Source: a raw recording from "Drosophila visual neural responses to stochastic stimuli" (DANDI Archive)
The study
The authors alter ion channel expression in single cell types of the fly's motion-detection circuit and ask how the timing of excitatory and inhibitory inputs relates to the speed tuning of the direction-selective T4 (light edges) and T5 (dark edges) cells.

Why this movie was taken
It is one of many recordings made to measure visual responses of individual cell types, in control and manipulated flies. It shows Mi1 neurons, excitatory medulla inputs to T4, in the optic lobe of a living female Drosophila whose Mi1 carries a dominant-negative eag potassium channel. The single grey panel is two-photon GCaMP6f fluorescence (930 nm), brighter when calcium rises. Visual stimuli were used in the session, but what was shown during this clip is not stored; stripes or uniform flicker are probably stray stimulus light. The clip covers raw frames 5373-6152 of 10105, 4 averaged per frame (about 0.31 s each), 0 to 59.69 s, assuming 13 Hz (the series header says 3 Hz). Frames appear already motion-corrected, and 97 strongly shifted raw frames were moved back, so black margins and jumps can be artefacts. Contrast is fixed, with 1 px smoothing; scale not recorded; view may be rotated or mirrored.

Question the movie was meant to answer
Does Mi1 calcium fluorescence change over time in this fly during the session, and if so where and when?

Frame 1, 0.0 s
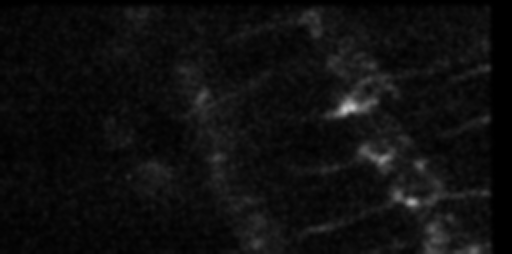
Mi1 neurons carry light-increment signals inward through the medulla, roughly one cell per column and so one per point in visual space. From other work, glutamate released by the lamina cell L1 inhibits Mi1. Brightening hyperpolarises L1 and lifts that inhibition, so Mi1 depolarises, calcium enters through voltage-gated channels, and its cholinergic output excites T4 dendrites in layer M10. Mi1 signals mostly with graded voltage, so its potassium conductances help set how quickly responses rise and decay. Here dominant-negative eag should weaken one such conductance, perhaps prolonging depolarisation, and GCaMP6f reports the calcium consequence, somewhat slowed by the indicator.

The Mi1 cells appear side-on, with thin, roughly parallel neurites linking two arbor layers. Mi1 normally arborises in M1, M5 and M9/10. The stronger layer has neurites continuing on both sides, so it is probably M5, and the fainter band could be M9/10 or M1.

Calcium signal is uneven now: a few varicosities in three neighbouring arbors of the stronger layer shine well above their connecting neurites, while the other layer is dim. Whether that reflects local activity, indicator level or focal depth cannot be told from one frame; only change over time will show it.

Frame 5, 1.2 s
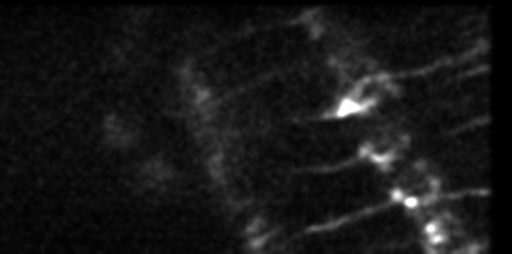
Several neighbouring Mi1 cells now raise their calcium almost together, just as the stimulus light probably brightens. Stray light in the tissue-free background, an indirect record of the stimulus, dips at 0.3 s and is clearly higher at 0.9 and 1.2 s. The arbors hold steady or dim slightly until 0.6 s, then roughly double by 0.9 s. By 1.2 s the uppermost of the three bright arbors has climbed to about 2.5 times its 0.6 s level, the middle one has levelled off, and a fourth arbor beyond them shows bright varicosities. This is the expected ON response: relief of L1 inhibition lets Mi1 depolarise and open voltage-gated calcium channels, although in other work GABA receptors as well as the glutamate-gated channel GluClα shape Mi1 responses (PMC6845231).

The connecting neurites brighten too, and the fainter layer nearly doubles, so calcium probably rises throughout the imaged parts of each cell. The added stray light is far too weak to produce the rise itself, and a dim rounded body beyond the fainter layer is unchanged at 0.9 s, which argues against a uniform gain change. The outlines stay the same between 0.6 and 0.9 s, so movement is not the cause.

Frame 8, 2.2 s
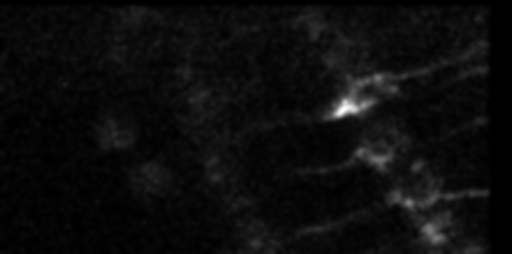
The Mi1 cells end their shared calcium rise abruptly as the stimulus light probably dims. Their arbors stay high from 1.2 to 1.8 s, then fall together within one frame by 2.2 s, when stray light in the tissue-free background also drops by nearly half. The middle, third and fourth arbors and the fainter layer lose about half their signal or more, while the uppermost loses only about a quarter. The outlines are kept, so this is better explained by calcium than by movement. A light decrement would depolarise L1, whose glutamate hyperpolarises Mi1 and closes its calcium channels, leaving pumps to clear calcium. The uppermost cell's slower decline could reflect slower clearance or higher indicator level; without a control, it cannot be attributed to weakened eag.

Two dim, rounded bodies beyond the fainter layer fall by roughly a third, less than most arbors, as expected if larger compartments clear calcium more slowly. They are probably Mi1 somata, which lie outside M1, so the fainter layer is more likely M1 than M9/10. The neurites on the other side of M5 would then lead toward M9/10.

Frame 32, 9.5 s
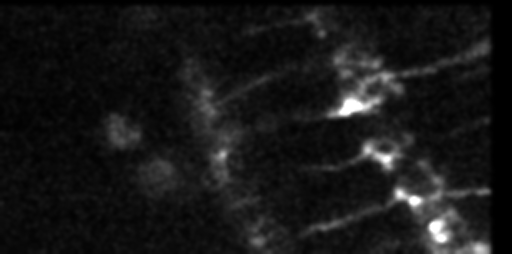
The Mi1 cells mostly lose calcium signal until 5.5 s, then raise it together in several steps. Between 3.4 and 5.5 s the arbors take on different outlines, so the plane probably moved to a different depth. From about 4.0 to 8.6 s fine stripes cross the field: the mean stray light is then steady, suggesting a fast, regular flicker that replaces slower brightness changes. Mi1 stays low for its first 1.5 s or so.

At 5.8 s all four M5 arbors and the probable M1 layer double or more within one frame, mostly in unchanged outlines. This is a shared calcium rise. Another peaks at 6.8 s, and by 8.0 s the uppermost and third arbors climb further, then by 8.3 s stand well above the middle one, as if columns receive unequal drive.

The strongest rise follows the loss of the stripes. Stray light jumps at 9.2 s, and from 9.2 to 9.5 s the middle and fourth arbors and both somata brighten while outlines in M5 and M1 hold. Relief of L1 inhibition by a light increment is the likely cause, with less need to invoke refocusing. An additional arbor does emerge, so a small focal contribution remains.

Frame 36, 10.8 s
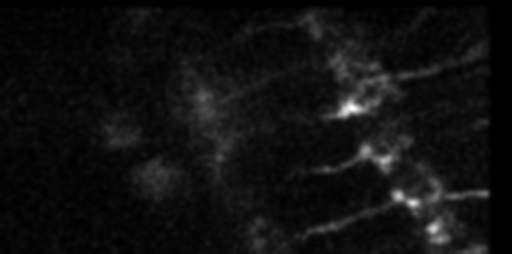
The Mi1 cells hold their calcium high for about a second, then lose much of it as the stimulus light probably dims. From 9.5 to 10.5 s stray light stays bright. The third and middle M5 arbors climb by another quarter while the uppermost declines modestly, so the columns peak at different times. By 10.8 s stray light falls by nearly a third, and the middle, third and fourth arbors lose about 40% in the same frame, while the uppermost keeps its brightest core. Their outlines are preserved and the connecting neurites dim less, so calcium clearance from the varicosities is a better explanation than movement. The light decrement probably restored L1 inhibition and closed Mi1 calcium channels; GCaMP6f can decay substantially within one such frame.

The probable M1 layer and one soma fade earlier and more gradually, while the other soma falls only slightly. That unevenness, and a faint neurite appearing beside the uppermost arbors, suggest some focal drift. A high plateau in bright light followed by a joint fall repeats the sequence at 1.2 to 2.2 s, but says nothing specific about eag.

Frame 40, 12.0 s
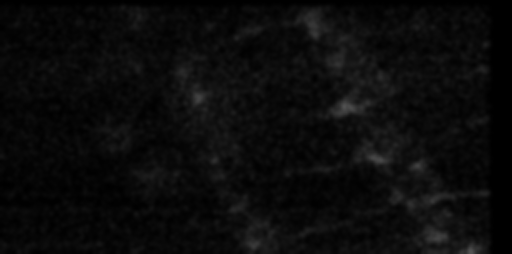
The Mi1 cells lose most of their remaining signal, in a slow phase and then a fast one, while the stimulus light probably stays dim. Until 11.4 s the uppermost and middle M5 arbors stay fairly bright while the third fades. By 11.7 s all four arbors lose 40 to 50% in one frame, and by 12.0 s they are fainter still. Stray light in the tissue-free background is low throughout, and one dark-to-bright boundary crosses the 11.7 s frame, so the light itself is changing during it.

The order suits calcium. At 11.7 s the somata lose only about a quarter, less than the arbors. By 12.0 s the more prominent soma has caught up, as expected if the cell body clears calcium later than fine processes. Sustained L1 inhibition in dim light would keep calcium channels closed and let pumps finish clearing. The outlines are largely kept, though the third arbor's varicosities blur and spots in the probable M1 layer partly recover after 11.7 s, so a little focal change adds to the fall. Any eag effect cannot be separated.

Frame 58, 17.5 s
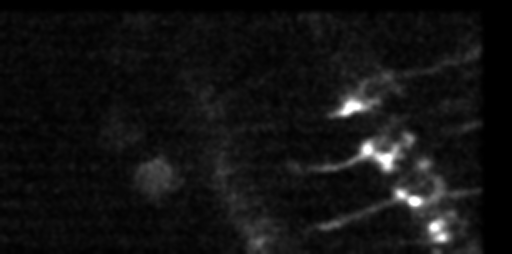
The Mi1 cells show a brief shared calcium rise, then a larger one. Stray light brightens at 12.6 s and is lower again from 12.9 s. The M5 arbors and the probable M1 layer peak one frame later, at 12.9 s, with outlines largely kept and little change in the somata, and by 13.5 s they are faint. That suits a brief light increment lifting L1 inhibition, reported slightly late by GCaMP6f.

Fine stripes return at about 14 s and persist, again with steady mean stray light. By 14.8 s the middle arbor and its neurite are bright while neighbouring arbors stay dim, and a soma brightens with them over the same second. Drive may have risen in that column first. However, the third arbor changes outline, so the plane has probably shifted toward these structures.

All four arbors rise at 16.6 s, blur and dim at 16.9 to 17.2 s, then double or triple within one frame by 17.5 s. Compared with 16.6 s, when the outlines match, they are 1.4 to 1.9 times brighter, while the soma gains only about a sixth. Calcium has therefore probably risen in the varicosities. Mean stray light does not step, so the drive here is unknown.

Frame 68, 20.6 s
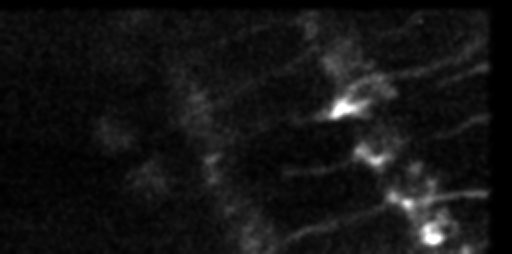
The Mi1 cells drop their shared calcium signal quickly after 17.5 s, then regain it and hold it. By 18.2 s all four M5 arbors are much dimmer with their outlines kept, while the more prominent soma dims far less. That suits calcium clearing from the varicosities faster than from the cell body. By 18.5 s all four arbors have partly recovered, so any loss of drive was brief. The fine stripes are still present at 18.2 s and mean stray light does not step down, so this dip cannot be tied to a light decrement.

The stripes end by 18.8 s and stray light stays fairly bright. From 19.1 to 20.0 s the uppermost, third and fourth arbors remain bright while the middle arbor and its neurite fade by half. Over this stretch the prominent soma fades, the other soma and the probable M1 layer become clearer, and another arbor appears beyond the uppermost. This roughly reverses the 14.8 s change, so the middle column's apparent early drive was probably mainly focal movement.

Stray light peaks at 20.3 s and all four arbors brighten to 20.6 s with outlines largely kept. This late rise is probably real calcium entry as L1 inhibition lifts.

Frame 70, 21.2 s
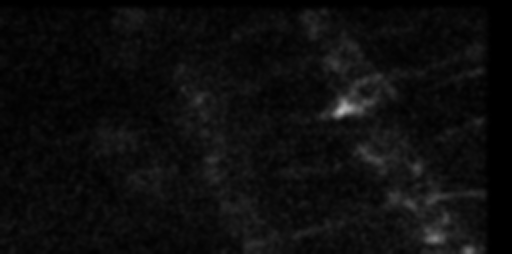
The Mi1 cells lose calcium signal together across the imaged columns, in two successive steps. Stray light has fallen from its 20.3 s peak, so a light decrement that restored L1 inhibition is the probable cause. All four M5 arbors dim by 20.9 s and again by 21.2 s. The middle, third and fourth lose about two thirds in all, while the uppermost loses about half and keeps a bright core, as it did at 2.2 and 10.8 s. That recurring remainder suggests slower clearance, more indicator or higher resting calcium in that cell. The outlines stay recognisable, though they change somewhat in the middle and third arbors. A fall over roughly 0.6 s fits GCaMP6f reporting calcium clearance after channels close.

The somata lose only about a fifth by 20.9 s, when the lower three arbors have already lost half, and fall by almost half by 21.2 s. That lag fits later clearance from the cell body and argues against a general loss of collected light. The third arbor's inward neurite also keeps more of its signal than its varicosities, so the loss is not uniform, although a small shift in depth could contribute.

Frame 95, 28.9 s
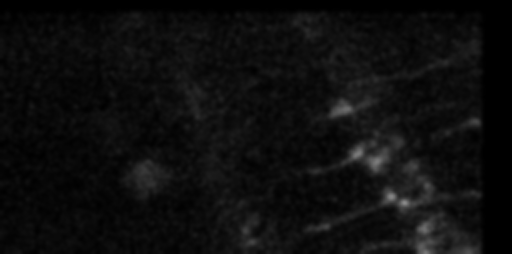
The Mi1 cells show two strong shared calcium rises separated by a deep trough. At 22.5 s their arbors blur. Stray light then jumps at 22.8 s, and by 23.1 s the uppermost arbor is nearly three times its 22.5 s level, with the third and fourth and the probable M1 layer also brighter. Refocusing contributes, but the rise follows the light increment, as expected when L1 inhibition lifts. By 23.7 s stray light and arbors have both fallen.

Fine stripes begin at about 24.0 s, and all four arbors lose about half or more in most columns as they appear. The arbors reach their lowest level by 25.5 s and have new outlines, so a change of plane adds to the trough. A smaller rise follows around 26.2 s and fades by 27.1 s.

From 27.1 to 28.0 s the calcium rise is large: each arbor gains three- to sixfold, and the last step, within one frame, keeps outlines in all four. The prominent soma nearly doubles in that step. The stripes persist with steady mean light, so no brightness step explains it. By 28.9 s the uppermost and third arbors have dimmed to about half or less of their peaks, while the soma loses less.

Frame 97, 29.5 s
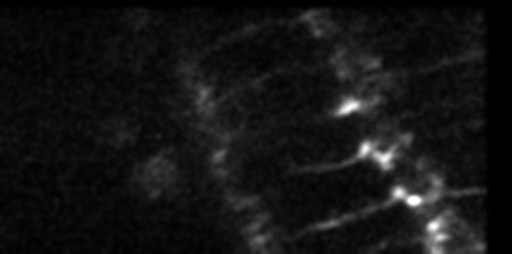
The Mi1 cells raise their calcium together after a step in which mainly one column changes. By 29.2 s one varicosity of the third M5 arbor brightens sharply while the uppermost and middle arbors dim slightly. The soma also fades and an inward neurite disappears, so the plane has probably moved, and this varicosity's lead is not good evidence for earlier drive in its column.

From 29.2 to 29.5 s all four M5 arbors brighten strongly within one frame, up to threefold in the uppermost, with outlines kept. The more prominent soma gains only about a third, while the probable M1 layer more than doubles. Depolarisation probably opened calcium channels in both arbor layers, with the larger cell body following less. The fine stripes ended by 28.9 s and stray light rises modestly to 29.5 s, which is compatible with a light increment lifting L1 inhibition. Outward neurites and arbors beyond the uppermost also emerge, so better focus probably adds to the rise.

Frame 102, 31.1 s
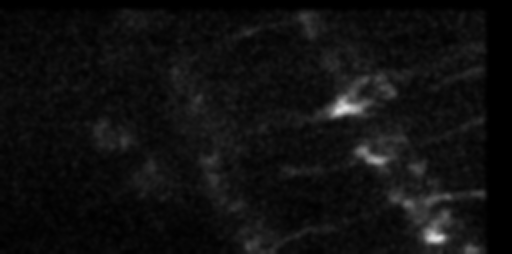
The Mi1 cells first move through the imaging plane, then show a small shared calcium rise and a larger fall. From 29.5 to 30.5 s the third M5 arbor loses its bright varicosities and its outward neurite fades, while its inward neurite strengthens to 30.2 s. Over the same second the uppermost arbor reveals a looped branch, and new neurites appear on the side leading toward M9/10. A change of depth therefore explains much of the third arbor's dimming, although calcium clearance may contribute. The uppermost and fourth arbors climb gradually meanwhile, in fairly bright stray light.

From 30.5 to 30.8 s the new outlines hold while the uppermost, middle and third arbors and the probable M1 layer gain about a fifth, and the fourth slightly less. By 31.1 s all four arbors and M1 lose 35 to 40% together, again with shapes kept. The more outward soma brightens by 30.8 s but then fades little, which argues against a pure loss of collected light. Calcium channels probably closed as L1 inhibition returned, with the soma clearing calcium more slowly. Stray light shows no clear step at the fall, so its trigger is uncertain.

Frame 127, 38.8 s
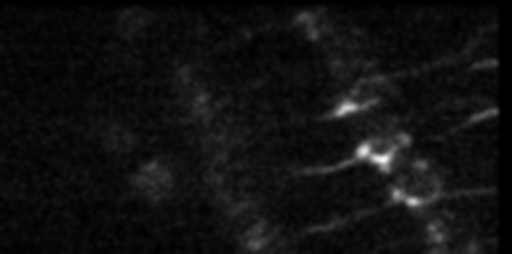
The Mi1 cells show one large shared calcium rise, a deep fall, then a series of brief rises. Stray light brightens at 32.3 s and all four M5 arbors and the probable M1 layer rise with it, outlines largely kept. The uppermost peaks at 32.6 s, so a light increment probably lifted L1 inhibition. By 33.5 s the fourth arbor has faded and a varicosity appears beyond the uppermost, suggesting focal drift.

Fine stripes return at about 34 s. By 34.2 s the uppermost arbor loses nearly two thirds of its signal in one frame, and by 34.5 s all four are near their lowest level while the uppermost and middle keep their shapes. As in earlier striped periods, calcium is low for the first two seconds or so, then climbs. Brief rises come at 34.8, 36.3 and 37.8 s, and the largest at 36.9 s, all in similar outlines. The stripes persist through these peaks and dips with steady mean light, so something faster than the recorded light, or movement, must set them.

At 38.8 s the third arbor shows a ring of branches, the middle and third arbors brighten and the other soma strengthens. That step is partly refocusing.

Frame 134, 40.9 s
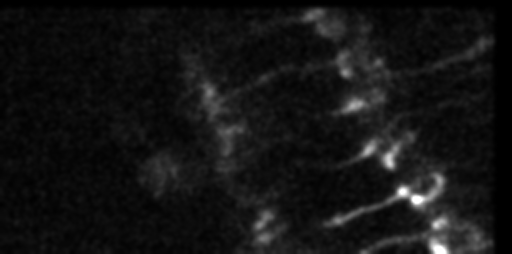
The Mi1 cells pass through a change of plane and a sharp fall, then show a net calcium rise clearest in the third column. At 39.1 s the stripes are ending, and the third M5 arbor and M1 brighten, but another arbor and its outward neurite emerge, so refocusing contributes. By 39.7 s stray light drops and all four arbors lose half or more within one frame, apparently a response to a light decrement. By 40.0 s bright neurites leading toward M9/10 are lost as the fourth arbor and its outward neurite emerge, so drift also contributes.

From 40.0 s the outlines hold. Stray light recovers at 40.0 s and all four arbors brighten at 40.3 s, one frame later. They dim at 40.6 s and brighten again by 40.9 s, when the third's varicosities, loop and outward neurite outshine their 40.3 s level. The soma varies less than the arbors, which suits calcium entry into the processes as L1 inhibition lifts. The one-frame dip may be brief channel closure and clearance, or fluctuating light collection; it is too short to separate them or reveal an eag effect.

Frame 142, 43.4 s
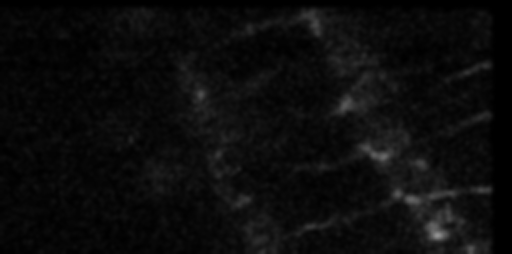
The Mi1 cells lose calcium signal unevenly, regain some, then drop abruptly as the stimulus light probably dims. From 40.9 to 41.2 s the third and fourth M5 arbors dim with outlines kept while the soma slightly strengthens. By 41.5 s stray light is lower and most arbors have lost about half, which suits calcium clearing from fine processes before the cell body as L1 inhibition returns. The third arbor and spots in the probable M1 layer partly recover at 41.8 s. By 42.5 s the third arbor's loop and outward neurite have faded as an inward neurite toward M9/10 emerges, so a drift in depth explains much of the later decline.

Stray light brightens around 42.2 to 42.8 s, and by 43.1 s all four arbors are brighter, most clearly at their varicosities. Renewed calcium entry is likely, though strengthening inward neurites mean refocusing contributes.

At 43.4 s stray light falls again, and the arbors and M1 drop by about half in one frame with outlines mostly kept. The third's inward neurite loses far less than its varicosities, though it remains dimmer than they are. A light decrement followed by channel closure and clearance is the best explanation, with only a minor part for movement.

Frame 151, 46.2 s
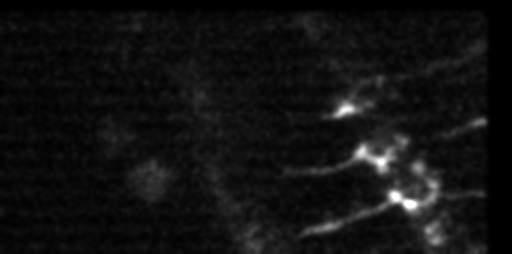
The Mi1 cells pass through another plane change, then show two calcium rises, the second larger. From 43.4 to 44.3 s the third and fourth M5 arbors blur and lose varicosities, so this early change is mainly focal. Fine stripes return at about 44.0 s, with steady mean stray light, and all four arbors are then near their lowest level, as in earlier striped periods.

By 44.9 s the uppermost and middle arbors brighten sharply while the third stays dim. Their outlines then hold as they lose about half by 45.5 s, and the prominent soma fades less. That suits brief calcium entry at varicosities, then clearance.

At 45.8 s all four arbors rise, nearly threefold in the third, and at 46.2 s they climb further. Their outlines are largely kept over this whole step, and the third's loop and outward neurite brighten along with its varicosities, so renewed calcium entry explains most of it and focus only a part. The probable M1 layer stays dim, which argues against a uniform gain change. Mean stray light hardly changes, so the stimulus feature driving these rises is not visible here.

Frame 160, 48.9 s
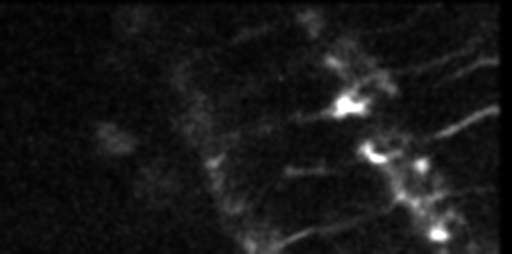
The Mi1 cells lose calcium signal in stages, then show one of the larger shared rises of this clip. From 46.2 to 47.4 s the uppermost and middle M5 arbors dim moderately while the more prominent soma changes little, which suits slow calcium clearance from fine processes. Sharper dips at 46.5 and 47.1 s come with blur and largely reverse, so they are mostly movement. By 48.0 s the soma fades too, and by 48.6 s the third arbor has lost its loop, the middle has changed shape and the other soma has appeared. A change of depth therefore explains much of the later loss. The uppermost arbor nonetheless rises at 48.3 s.

From 48.6 to 48.9 s the stripes end, stray light steps up, and all four arbors brighten 1.6- to 2.3-fold in unchanged outlines. The probable M1 layer and the outward soma at least double as well, so calcium probably rises through the imaged cells instead of only at M5 varicosities. A light increment lifting L1 inhibition is the likely cause. Branches emerging beyond the uppermost arbor suggest that better focus adds to the rise.

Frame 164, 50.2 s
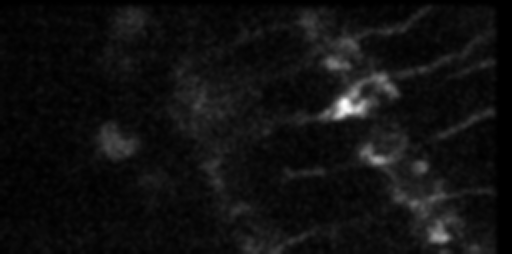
The Mi1 cells hold part of their shared calcium rise for about a second while the stimulus light probably stays bright, then lose it across the imaged columns as the light falls. By 49.2 s the middle M5 arbor and the isolated varicosity inward of it have already dimmed, while the uppermost stays bright and reveals its looped branch. Some of that early difference between columns is therefore probably focal.

From 49.5 to 50.2 s the varicosities of all four arbors fade in two steps and the probable M1 layer weakens, with the outlines largely kept. The second step coincides with a sharp drop in stray light, which points to a light decrement. The outward soma, which brightened by 49.5 s, loses only about a seventh in the last frame, against a quarter to a third or more in the arbors, which argues against a general loss of collected light. Calcium channels probably closed as L1 inhibition returned, with pumps clearing the fine processes before the cell body. However, neurites leading toward M9/10 from the uppermost arbor and the one beyond it strengthen by 50.2 s, so a drift in depth also contributes, and the decay time cannot be used to judge weakened eag.

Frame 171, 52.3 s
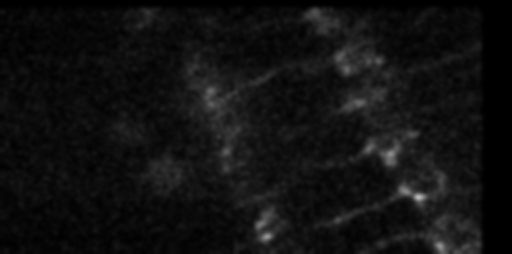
The Mi1 cells show another shared calcium rise and fall that follow the stray light, bracketed by changes of depth. Stray light doubles at 50.5 s, and the varicosities of the middle M5 arbor double in the same frame while the uppermost gains less, with both outlines largely kept and the outward soma slightly fainter. That suits calcium entry into the processes as a light increment lifts L1 inhibition again. By 50.8 s the third arbor brightens with its ring of branches and the other soma emerges, so refocusing inflates this column's later peak.

The arbors decline little by 51.1 s. They then fall together by 51.7 s, most by about 40% in one frame, as stray light drops, with their shapes largely kept. Calcium channels probably closed as inhibition returned. Both somata fade by a third to a half in the same frame, more than at 50.2 s, so some loss of focus probably contributes.

By 52.3 s stray light has risen again. The third arbor strengthens, but the uppermost has lost its loop and its outline has changed, and the somata stay dim. This late divergence between columns is probably mainly focal, not unequal drive.

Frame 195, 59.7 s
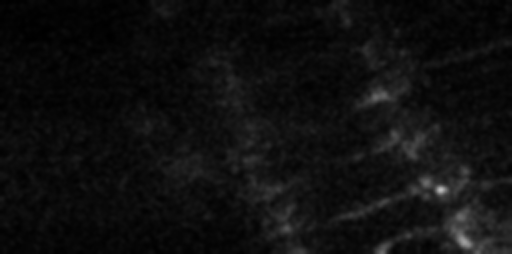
The Mi1 cells end the clip with two more calcium rises, separated by a deep fall and a change of plane. By 53.5 s the middle, third and fourth M5 arbors and a cluster in the probable M1 layer brighten with outlines kept, while the prominent soma gains little. That suits calcium entry into the processes, probably as L1 inhibition lifted. Fine stripes return at about 54 s and by 54.8 s all arbors are dim, as at earlier stripe onsets, although the soma fades too and the uppermost and fourth change outline, so drift contributes.

By 56.0 s the middle arbor has a new curved outline. All four arbors brighten at 56.6 s and hold until 57.2 s, then lose about half together in one frame by 57.5 s, a shared fall. The uppermost and third partly recover by 58.5 s while the middle does not. The stripes end by about 59 s, but every outline then changes as the tissue shifts, so the final brightening of the third and fourth arbors is probably largely focal.

Mi1 calcium therefore fluctuates repeatedly, and in the stripe-free periods it follows stray stimulus light with little delay, but no eag effect can be isolated.

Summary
Mi1 neurons carry light-increment signals through the medulla to T4. From other work, brightening reduces inhibitory glutamate release from L1, so Mi1 depolarises, calcium enters through voltage-gated channels and its cholinergic output excites T4. GluClα and the GABA receptor Rdl both contribute to Mi1's ON response (PMC6845231). Weakened eag could prolong depolarisation, but this clip alone cannot show it.

Here the M5 arbors of neighbouring Mi1 cells repeatedly brightened and dimmed together. Stray light in the tissue-free background gives an indirect record of the stimulus. It alternates about every 5 s between fine stripes with a steady mean, probably a fast flicker, and slower irregular brightness changes. In the stripe-free periods calcium followed the light with little delay: rises came with or just after brightening at 0.9, 9.5, 12.9, 23.1, 32.3, 40.3, 48.9 and 50.5 s, and falls with dimming at 2.2, 10.8, 39.7, 43.4, 50.2 and 51.7 s. Light increments relieving L1 inhibition, and decrements restoring it, are therefore the probable cause. In striped periods calcium was low for the first two seconds, then climbed, with large rises at 5.8, 17.5, 28.0, 36.9 and 45.8 s that no step in mean light explains.

Repeated movement through the imaging plane, notably at 3.4-5.5, 14.8, 38.8 and 58.8-59.7 s, made some differences between columns focal.

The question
Yes, in part. Mi1 fluorescence changes throughout the clip, across M5 arbors, M1, neurites and somata. It is brightest around 1-2, 9-10.5, 17.5-20.6, 28-31 and 49-51 s and faintest near 13.5, 25.5, 34.5 and 54.8 s. The signal follows the roughly 10 s stimulus cycle: M5 is lowest at stripe onset and highest around stripe end, and the probable M1 layer is nearly twice as bright without stripes. In the stripe-free periods, stray light correlates at about 0.6 with M5 signal one frame later and much less with signal one frame earlier, as expected if light drives calcium. Movement also follows the cycle, so it adds to the changes. The final state at 59.7 s is confounded by movement. The exact stimulus, exact kinetics and an eag effect cannot be judged; all times depend on the assumed 13 Hz.

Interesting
1. M5 varicosities change most in absolute brightness and most abruptly from frame to frame, but over the whole clip the somata vary by a similar proportion, about fourfold. At several falls, such as 11.7 and 20.9 s, the somata lag the arbors. Slower clearance from a larger volume would explain this. I am fairly sure of the pattern, not the cause. Co-expressed tdTomato would correct for movement and indicator amount.

2. Neighbouring columns change together because the light probably changes over much of the eye. I am fairly sure of the link to light in stripe-free periods; another recording of the same fly shows a similar lead of light over signal. The shared rises during stripes remain unexplained and could reflect patterned stimuli, movement or behavioural state. A stored stimulus trace, plus recording in darkness and of walking, would separate these.

3. The uppermost cell keeps more of its signal than its neighbours during the falls at 2.2, 10.8 and 21.2 s, as if it clears calcium more slowly or holds more indicator. Likewise, the third cell's inward neurite loses less than its varicosities at 43.4 s. I have low confidence that either reflects eag, because depth changed and no matched control was measured. Fast volumetric imaging of M5 and M10 in control and eag-manipulated flies, with known light steps, would test it.

